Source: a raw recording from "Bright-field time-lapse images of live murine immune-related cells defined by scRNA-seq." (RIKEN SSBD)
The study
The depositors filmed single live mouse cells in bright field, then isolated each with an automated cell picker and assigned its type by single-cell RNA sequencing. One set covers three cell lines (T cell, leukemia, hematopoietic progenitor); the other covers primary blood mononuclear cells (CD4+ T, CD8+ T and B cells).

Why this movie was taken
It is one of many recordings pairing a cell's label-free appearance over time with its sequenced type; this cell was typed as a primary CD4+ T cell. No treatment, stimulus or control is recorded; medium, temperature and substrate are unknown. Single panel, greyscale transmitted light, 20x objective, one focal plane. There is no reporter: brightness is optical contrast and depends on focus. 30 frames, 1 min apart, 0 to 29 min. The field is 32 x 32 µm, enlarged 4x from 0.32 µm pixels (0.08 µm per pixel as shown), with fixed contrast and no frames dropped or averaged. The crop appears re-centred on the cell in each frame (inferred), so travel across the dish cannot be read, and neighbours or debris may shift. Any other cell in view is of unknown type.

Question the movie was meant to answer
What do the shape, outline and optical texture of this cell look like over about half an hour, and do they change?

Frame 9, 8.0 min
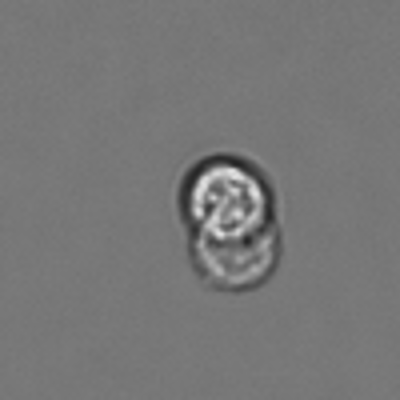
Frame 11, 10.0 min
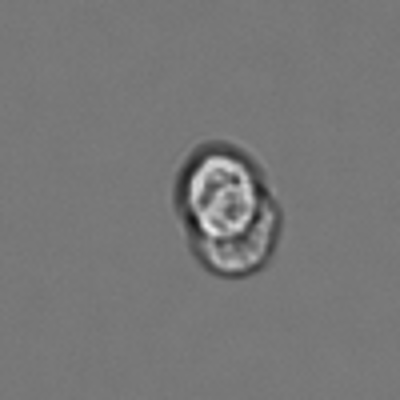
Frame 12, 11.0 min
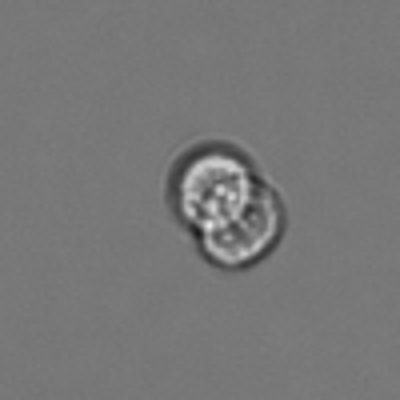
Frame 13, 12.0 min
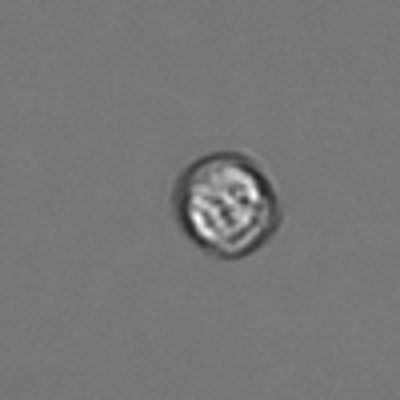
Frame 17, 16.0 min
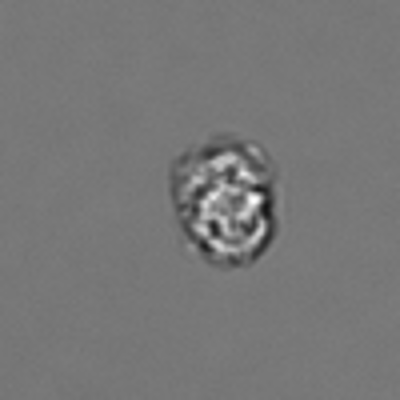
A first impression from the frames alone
The paler image swaps to the opposite side of the cell after the two images reach equal strength. Seen: until 13 min the weaker outline lies mostly on one side of the T cell. At 11 to 13 min the two are almost equal. From 15 min the pale material (knob, shoulder, mottled lobe at 18 min, cap at 19 min) lies mainly on the opposite side. Inference: this is what a gradual cross-fade between successive exposures of a cell drifting in a steady direction would give, because first the later and then the earlier position is the faint one. The notes did not use this. It means the shoulder, mottled lobe and cap are probably not large blebs, while the small knobs remain real. One tension: frames at 14 and 15 min should share an exposure, yet one is smooth and the other ragged.

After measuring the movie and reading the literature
Overlapping camera tiles double-exposed a drifting T cell
The pale second outline that changes sides around 12 to 15 minutes is best explained as the same cell recorded twice while it drifted through a strip where two overlapping camera pictures were blended, not as a second cell or a large bulge.

Two things come first. The original tiles are not available, so stitching is inferred from what it leaves in the background. And the two cell images could not be separated after about 9 min: that fit passed only one of four synthetic controls.

The pale twin does change sides, in this one cell and in none of the five other movies. It lies below until about 11 min and mainly above from 15 to 20 min. Weak-side offset goes from +1.0 to -0.4 um. That measure alone is not proof: a ghost-free cell with real protrusions spans a similar range, frame 18 shows no offset, and the asymmetry nearly vanishes after 21 min.

The stronger evidence is in the empty background. Fixed pattern lets the crop's path be recovered (78 of 78 registered pairs agree). Grain then follows field row (R2 0.94) better than frame (0.66), and its within-frame gradient reverses: -0.81, 0.02, +0.74 in early, middle and late frames. A blend linear in row fits with R2 0.89, against 0.53 for one linear in time. Fitted without frames 9-20, it still predicts them (0.668 against 0.665). The predicted weights become equal at 13-14 min, about when the cell's two images do. Consecutive frames share no extra noise, whereas a simulated temporal cross-fade does. So the first reader was right about a cross-fade of two exposures, wrong that they are successive time points.

Two of five other movies have ghosts, both with reduced and spatially graded grain; in three with flat grain no paired outline was seen in 90 of 90 frames. Not everything fits neatly: in plate7_40 grain falls a frame before a second outline is clear, and row, column and time are hard to separate there.

Processing of raw data is therefore the finding: blending upstream of the crop could produce it, and probably did. Enlargement, fixed contrast or re-centring for this scan could not, because none of these depends on field row. The record is silent on tiling.

For the biology, the twin in frames 2-12 should not be read as a neighbour or bleb. The lobe and cap of 15-19 min lie where a ghost is expected and cannot be counted as large blebs, but a real contribution is not excluded. The ragged edge and later spikes are probably real, as smooth outlines would not sum to them; this is inference. Drift ends by about 25 min as spikes appear; attachment is untested.

Nearest paper opened: PMC11512480, ghosting in stitched overlaps. What remains is a quality check for these three movies: flag frames with lowered background grain before measuring shape.

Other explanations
1. Whole-frame cross-fade of successive time points (first reader): under 2%. It needs one weight per frame, but grain varies within frames. It also predicts shared noise: registered lag-1 correlation is 0.107 (frames 9-22), equal to lags 2-5 (0.100-0.110); a synthetic cross-fade of plate8_37 gives 0.493.
2. A second cell circling the T cell: under 2%. It would not make background grain depend on field row, nor link ghost to grain in 3 of 3 ghosted movies.
3. Large real blebs: about 2% as the cause of the twin in frames 2-12. As a main contributor to the lobe and cap of frames 16-20, about 30%: the two images could not be separated, and plate1_3 shows that T cells here do make large protrusions without any ghost.
4. Focus change: could change cell contrast; does not predict the held-out grain or its gradient; under 2%.
5. Compression, enlargement or cropping for this scan: under 1%; see full report.

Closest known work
PMC11512480 (vEMstitch; opened at the ghosting passages) is nearest: it describes ghosting in the fused overlap of stitched tiles. Same: a doubled image confined to the overlap. Differs: electron microscopy, with ghosting from misregistration and distortion rather than movement between exposures.
PMC5504007 (MIST; opened): overlapping tiles in live time-lapse at 10% overlap, with linear or non-linear blending in overlaps. Differs: the passages read do not describe moving cells appearing twice.
PMC11244014 (not opened): blending and parallax in general image stitching.
Left as new: only that this dataset contains such frames, and that background grain reveals them. That moving objects ghost in blended mosaics is general knowledge, so no novelty is claimed.

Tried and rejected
Temporal cross-fade: worse fit, and no shared noise although the same test detects a synthetic case.
Two-image fit for ghost displacement: gave plausible values in frames 2-9, mean (1.1, 2.8) um against (2.5, 4.6) um per minute, but recovered the true shift in only 1 of 4 synthetic controls (weight 0.30; failed at 0.15, 0.70 and 0.85), and returned zero or erratic shifts in frames 10-30. The half-minute tile delay therefore rests on a poorly validated fit.
The proposed test that the second image of one frame matches the first of the next was not done by image matching, because the images could not be separated; the shared-noise test stands in for it.
Position recovery breaks in the later part of plate3_33, and in parts of plate7_40, plate3_75 and plate1_3; only limited runs were used in a check. plate8_37 stayed registered.
The 14 to 15 min tension (smooth, then ragged) does not arise under tile blending, where successive frames share no exposure; this is reasoning, not a separate test.

